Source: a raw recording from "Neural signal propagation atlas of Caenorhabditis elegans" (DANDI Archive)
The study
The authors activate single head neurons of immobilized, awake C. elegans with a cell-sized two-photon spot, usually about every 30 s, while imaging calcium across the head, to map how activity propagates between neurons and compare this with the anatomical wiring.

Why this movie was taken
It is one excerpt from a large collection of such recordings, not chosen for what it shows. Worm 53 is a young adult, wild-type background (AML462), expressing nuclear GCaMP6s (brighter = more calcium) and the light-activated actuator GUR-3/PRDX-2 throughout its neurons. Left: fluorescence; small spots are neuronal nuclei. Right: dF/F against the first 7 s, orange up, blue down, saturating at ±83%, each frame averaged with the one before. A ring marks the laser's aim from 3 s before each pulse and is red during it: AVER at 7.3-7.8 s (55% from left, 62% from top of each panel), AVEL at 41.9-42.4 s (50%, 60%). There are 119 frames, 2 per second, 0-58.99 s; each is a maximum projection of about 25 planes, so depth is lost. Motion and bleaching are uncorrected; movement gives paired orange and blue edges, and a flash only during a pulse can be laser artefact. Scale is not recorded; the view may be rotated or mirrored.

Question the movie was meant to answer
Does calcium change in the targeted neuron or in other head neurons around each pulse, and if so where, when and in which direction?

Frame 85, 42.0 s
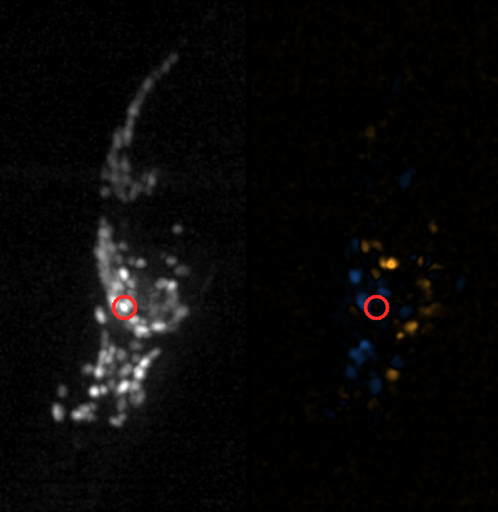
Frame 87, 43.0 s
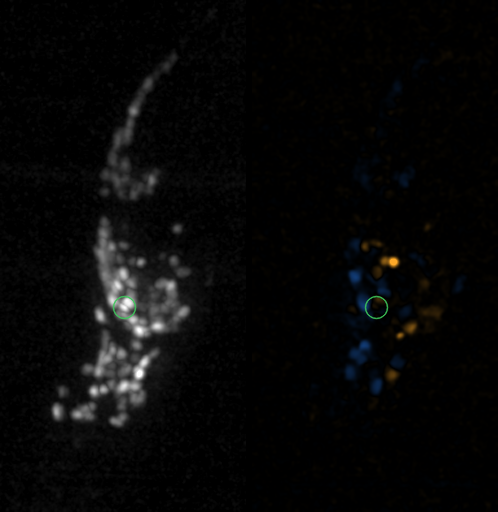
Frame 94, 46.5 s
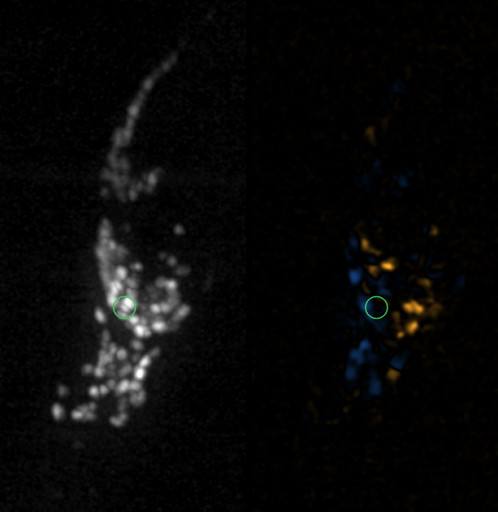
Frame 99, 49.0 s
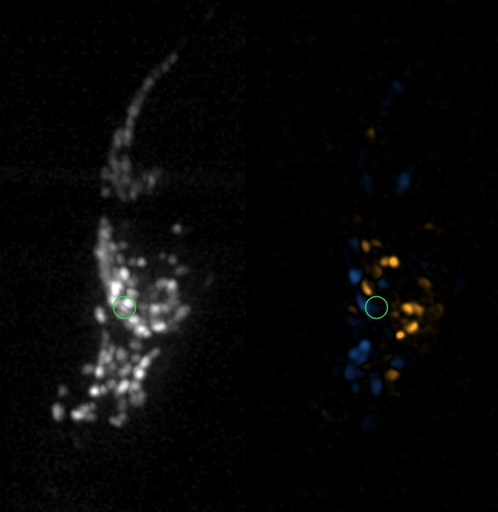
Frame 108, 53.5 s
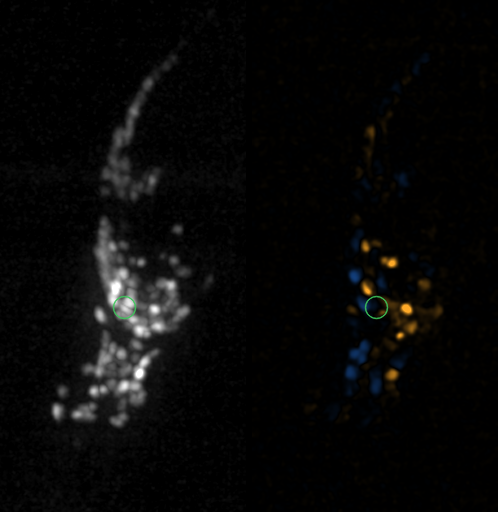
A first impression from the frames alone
A nucleus dimming for half a minute partly recovers in the pulse frame and stays recovered. Frames: this nucleus loses about half its brightness from about 12 s, steps up by about 30% in the frame taken 0.1 s into AVEL's pulse, and keeps that gain to the end. A second flank nucleus that dimmed alongside it stays low, which serves as an internal comparison. Established knowledge: nuclear GCaMP6s normally reports more slowly than this. Inference: light may have changed the reporter itself, the tissue may have shifted locally, or spilled light may have reversed a decline in activity. If it is a lasting effect of light on the reporter, it could mimic a sustained response in other recordings.

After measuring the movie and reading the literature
Neighbour of a laser-targeted neuron brightens around the pulse
In one trial, a nerve cell next to the laser's target that had been fading for half a minute brightened by about 40% over a few seconds around the pulse and stayed brighter, but the rise may have begun just before the light came on, so the pulse is a likely cause and not a proven one.

What counts against the finding comes first. In this single trial the brightening cannot be tied to the light. A ramp fitted without the pulse frame starts at 40.75 s, about a second before the AVEL pulse, with a 95% range from about 2 s before it to just after its start; 94% of resamples fall before the pulse. The last frame before the pulse is already slightly high. The fit depends on the assumed shape, and an instant step fits best after the pulse. The claimed jump within the pulse frame also fails: that frame carries laser haze of 4 to 8 counts on this side, against about 11 in the nucleus.

What is seen is nevertheless real. The nucleus, about 11 raw pixels from AVEL's aim, fades by half from about 11 s, then gains 42% and keeps most of it to the end; the largest comparable rise elsewhere in its trace is 9%. It rises in both sweep directions. The one comparison nucleus stays low. Head registration does not step.

A lasting light effect on the reporter is unlikely. Of seven nuclei at an aim, three keep almost none of their flash, three keep 9-20%, and one rises slowly, as calcium would. The known GCaMP conversion loses green signal.

A pulse-linked calcium rise is the best reading, at about 60%. Near-aim nuclei rise by at least 20% in 8 of 30 real windows and 2 of 344 overlapping sham windows. In three of five other movies, 5 of 18 nuclei more than 5 raw pixels from an aim do so, though two may be RMFL itself. Neighbours in the second AVEL-targeted worm stay high for tens of seconds. This supports the kind of event, not the timing of this one. Against it, 4 of 62 other nuclei make steps of 35% or more, one of them twice, so a spontaneous start keeps about 25%.

The display could contribute. Projection hides depth, and two other nuclei change in one sweep direction only at this time, so a local depth shift keeps about 10%. The left panel is not averaged in time, so averaging did not create an early onset; half-second sweeps limit timing to about a frame. The excerpt holds only one AVEL pulse.

Untested: whether AVEL or spilled light drove the nucleus, and its name. The nearest paper, PMC10632145, reports AVER activating AVAR and most close neighbours staying silent. What is left is one further, uncertain example.

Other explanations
1. Spontaneous rise that began just before the pulse (about 25%). For: the onset fit and frame 84; 4 of 62 other nuclei make a step of 35% or more at some time, 0.47% of nucleus-frames, and (140,262) does so twice, near frames 18-26 and 50-56. H and G also switch up 2-5 s later, which could be one network event. Against: the sham rate above.
2. Local depth shift or spill from neighbours (about 10%). For: a maximum projection; F (124,273) changes in odd frames only (73 to 94; even 84 to 81), and (98,371) falls in even frames only (84.6 to 72.8), so sweep-dependent changes do occur at this time. Against: A rises in both directions; C, (130,283) and G barely change.
3. Lasting light effect on the reporter (about 5%). For: 3 of 7 nuclei at an aim flash and keep a small late gain (+9%, +12%, +20%). Against: 3 of 7 keep almost none (-2% to +6%); the seventh, RIVL, rises slowly to +231%, as calcium would. None keeps a flash-sized gain directly from the pulse frame. A may also rise before any light.
4. Ring overlay alone: excluded by masking.

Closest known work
PMC10632145 (opened, passages): nearest. Same dataset, AVER to AVAR activation, most close neighbours silent. Left as new: one unnamed neighbour of AVEL whose decline reverses around a pulse, in one trial.
PMC11228852, TWISP (opened, passages): same strain and 850 nm pulses; AIYL evokes AIM; the passages read mention no lasting reporter change.
PMC4575167 (opened, passages): blue-green light turns GCaMP6s from green to red after 10 s or more; it loses green signal, the opposite direction, at another wavelength and dose.
PMC10846536 (opened, passages): two-photon stimulation usually spreads wider than the cell, in mouse and zebrafish with other opsins.
PMC13014349 (abstract only): off-target stimulation of nearby neurons.

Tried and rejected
Ring overlay (masked; gain stays). Drift (sub-pixel). One-frame step (haze in frame 85). Whole-head change (median +0.4%). Sweep-direction artefact for A (both directions rise). My earlier statement that the rise takes 1-2 s after the pulse frame: replaced, because a check allows an onset at frames 80.5-85.5. My earlier coincidence estimate of a few percent: withdrawn, because it assumed the event followed the pulse. Tables in checks omit A (ring mask); a check includes it (+45%). D and G reach display saturation, so their sizes are lower limits.

